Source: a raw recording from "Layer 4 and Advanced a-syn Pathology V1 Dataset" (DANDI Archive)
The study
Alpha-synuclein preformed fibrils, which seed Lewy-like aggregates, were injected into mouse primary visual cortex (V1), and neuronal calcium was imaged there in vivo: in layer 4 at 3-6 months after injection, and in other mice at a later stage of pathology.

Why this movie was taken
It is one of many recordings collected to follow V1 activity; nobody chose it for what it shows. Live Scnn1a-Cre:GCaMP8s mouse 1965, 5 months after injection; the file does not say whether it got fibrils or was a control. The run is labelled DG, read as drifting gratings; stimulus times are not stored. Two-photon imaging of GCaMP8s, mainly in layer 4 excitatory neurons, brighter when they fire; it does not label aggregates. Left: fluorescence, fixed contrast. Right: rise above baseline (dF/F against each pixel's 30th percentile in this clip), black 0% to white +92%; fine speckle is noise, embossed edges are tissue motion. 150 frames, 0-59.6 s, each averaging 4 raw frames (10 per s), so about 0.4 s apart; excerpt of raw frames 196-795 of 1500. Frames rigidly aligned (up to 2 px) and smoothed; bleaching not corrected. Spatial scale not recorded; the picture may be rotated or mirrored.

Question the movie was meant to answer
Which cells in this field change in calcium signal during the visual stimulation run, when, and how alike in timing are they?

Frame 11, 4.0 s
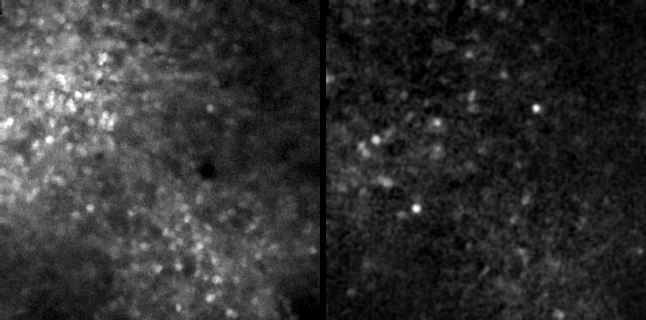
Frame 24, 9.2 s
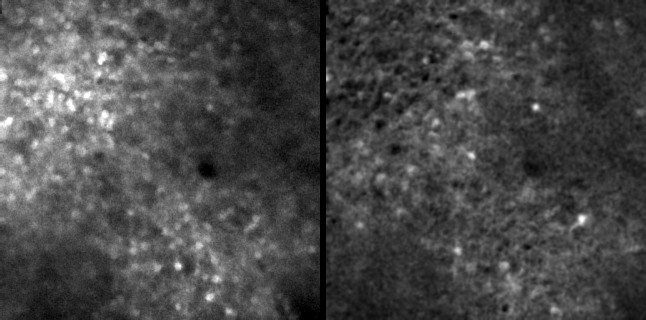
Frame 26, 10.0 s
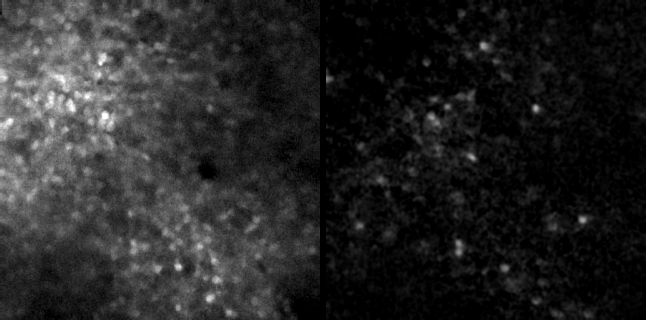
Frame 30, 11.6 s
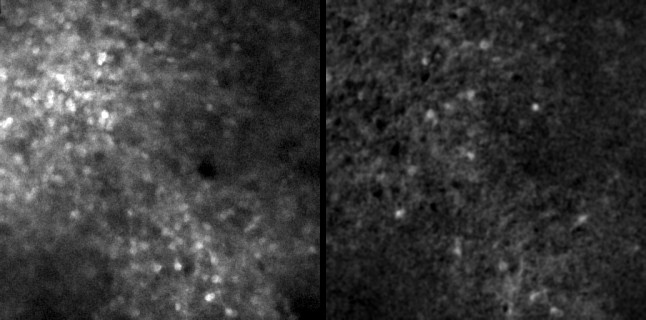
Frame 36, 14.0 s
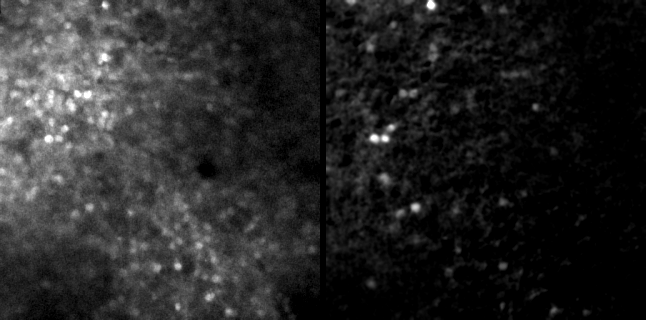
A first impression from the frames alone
The same small set of separate neurons is active together at about 3 s and again at about 13-15 s, and two of them again at about 37 s. The notes treat the 12.4-13.2 s group as new. In the close-ups, three separated sites that are active at 3.2-4.0 s reappear at matching places at 13.6-15.2 s: the left member of the later touching pair, a soma below it, and the isolated soma. At 13.6 s they return with extra members, including the right partner and a stronger third neighbour. At 37.2 s the two lower sites are bright together again, but the pair member is not. Repeated, partial membership suggests a recurring ensemble: either one stimulus repeating, two similar gratings sharing some cells, or an internally reactivated assembly. The onsets (about 2-3, 12.4-13.2 and 36.8-37.2 s) do not all fall at the same phase of the 4 s rhythm, so simple stimulus repetition is not established. The matches were made by eye.

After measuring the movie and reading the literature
Same few visual-cortex cells fire together again
Five neighbouring mouse visual-cortex cells lit up together twice, at about 2 s and 12.4 s, and unequally at about 36.5 s; a shared preference for a repeating visual stimulus is the likeliest cause, but it could not be tested because stimulus times are missing.

What was not testable comes first: stimulus times, behaviour and a stimulus-free run are missing, and the best-matched pair of events does not fit the apparent stimulus rhythm. The cause is therefore inferred.

What is seen is solid. Five of five named cells (a touching pair, a third neighbour, a soma below and an isolated soma about 80 px away) rise together at two of three times: 1.7-2.0 s and 12.4-12.5 s. At 36.4 s the isolated soma fires strongly, the lower soma is already rising, and the other three give small events of 0.2-0.4. Positions match within about two pixels. The right partner and third neighbour, which the first reader took as additions at 13.6 s, were already active in the first event.

Joint events exceed circular shifts: two with all five cells, none expected, though the cells were chosen after seeing them. Across 286 sites, patterns at 1.2 and 12.0 s correlate at 0.62, the best in the clip, against a shuffle maximum near 0.38. With the named cells removed, the three events still correlate at 0.43-0.45, and 0 of 5000 permutations that keep each frame's synchrony reach this. But strict onset calls find no shared sites outside the named group between events 1 and 2, so a wider ensemble is only weakly supported. The lower soma also fires alone at 32 s.

Why? Similarity against lag is modulated at 4 s in six of six movies, above shuffles and other periods. I infer that 4 s is the trial cycle and that similarly tuned cells are re-recruited. Events 2 and 3 are six cycles apart. Event 1 precedes event 2 by 2.66 cycles, so the first reader was right that simple repetition is not established. Further points against: folded onsets are not significant in this movie, only 14 of 26 recurrences lie near the grid, and the whole-field period drifts. Strong off-grid recurrences also occur in three of five other movies, so this one is not special. An intrinsic assembly, arousal or eye movements remain possible.

Motion predicts at most about 12% change where 97-139% is seen; axial motion was not measured. Four-frame averaging hides order below 0.4 s.

The same cells could not be followed in other movies. Recurring ensembles with partial membership are published for layer 2/3 of mouse V1 (PMC8376248). What remains is one example in a layer 4 line, from a mouse whose treatment is unknown. It says nothing about synuclein.

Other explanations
1. Internally reactivated assembly or stimulus-independent shared input: about 12%. For: event 1 off the grid; similarity survives removal of the whole-field signal. Against: events 2 and 3 six cycles apart; no positive evidence of internal origin. Off-grid recurrences with r above 0.55 also occur in 3 of 5 other movies (8 pairs, 6 of them in one movie of mouse 1303), so one here is not special; they could equally be intrinsic there.
2. Arousal, running or eye movements as the main driver: about 15%. For: irregular whole-field signal in the first 6 s and no behavioural record. Against: only 12, 26 and 25 of 286 sites pass onset detection at events 1, 2, 3, and the whole-field change at event 1 is slightly negative (-4.3 units).
3. Motion or focus: about 2%. Against: shift explains 4-10% of variance; cells differ in decay and D fires alone. Axial motion was not measured.
4. Neuropil or chance: about 1%. Against: neuropil subtraction and both nulls. A, B, C are close enough for mutual bleed; E is about 80 px away and correlates 0.81 with A.

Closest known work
Nearest: PMC8376248 (opened, parts): layer 2/3 mouse V1 ensembles, at rest and with drifting gratings, found by circular-shift coactivity and pattern similarity; stable ensembles keep part of their members across sessions. Same: recurring coactive cells and a similar test. Differs: layer 2/3, GCaMP6, known stimulus times, no fibril study. Left as new: only the layer 4 line and GCaMP8s, in one mouse.
PMC11015011 (opened, passages): layer 2/3 V1 ensembles predicting grating orientation. Differs in layer and known stimuli.
PMC6971207 (opened, passages): Scnn1a-Cre layer 4 V1 calcium responses to phase-reversing gratings; no ensembles in the passages read.
PMC8643497 (opened, passages): fibril-seeded mice, somatosensory cortex, pairwise correlation raised during whisking, not at rest.
PMC11785254 (opened, one passage): fibril-seeded rodents, spike coherence; no visual cortex in that passage.

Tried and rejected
- First shuffle maxima of about 0.8 came from wrap-around pairs (0.8 vs 58.0 s); excluded.
- A 3.5 s cycle fits the three event times arithmetically, but lag structure at 3.5 s is 0.11 against 0.56 at 4 s here.
- 4 s folding of discrete onsets: significant only in the two other movies of mouse 1965 (p=0.002, 0.001), not in this movie or the three other mice (p 0.11-0.74).
- Following the cells across movies of mouse 1965: match scores 15.1 and 13.4, against 16.1 for an unrelated mouse and 75 for two halves of this movie.
- My first report said off-grid recurrences occurred 'in other mice' at 21.2 s with r 0.58; that pair is from the same mouse (3 months). The other-mouse cases, mouse 1303, are 18.8 s (0.64) and 21.2 s (0.57).
- Processing: no spatial projection is described. Averaging four frames limits timing to 0.4 s, so order within an event is unresolved. The 60 s excerpt of 150 s cannot show how often the set recurs. The 30th-percentile baseline and alignment scale or shift traces but could not create separate spots returning at the same places. Traces were taken from the left panel, 8-bit and re-linearised.

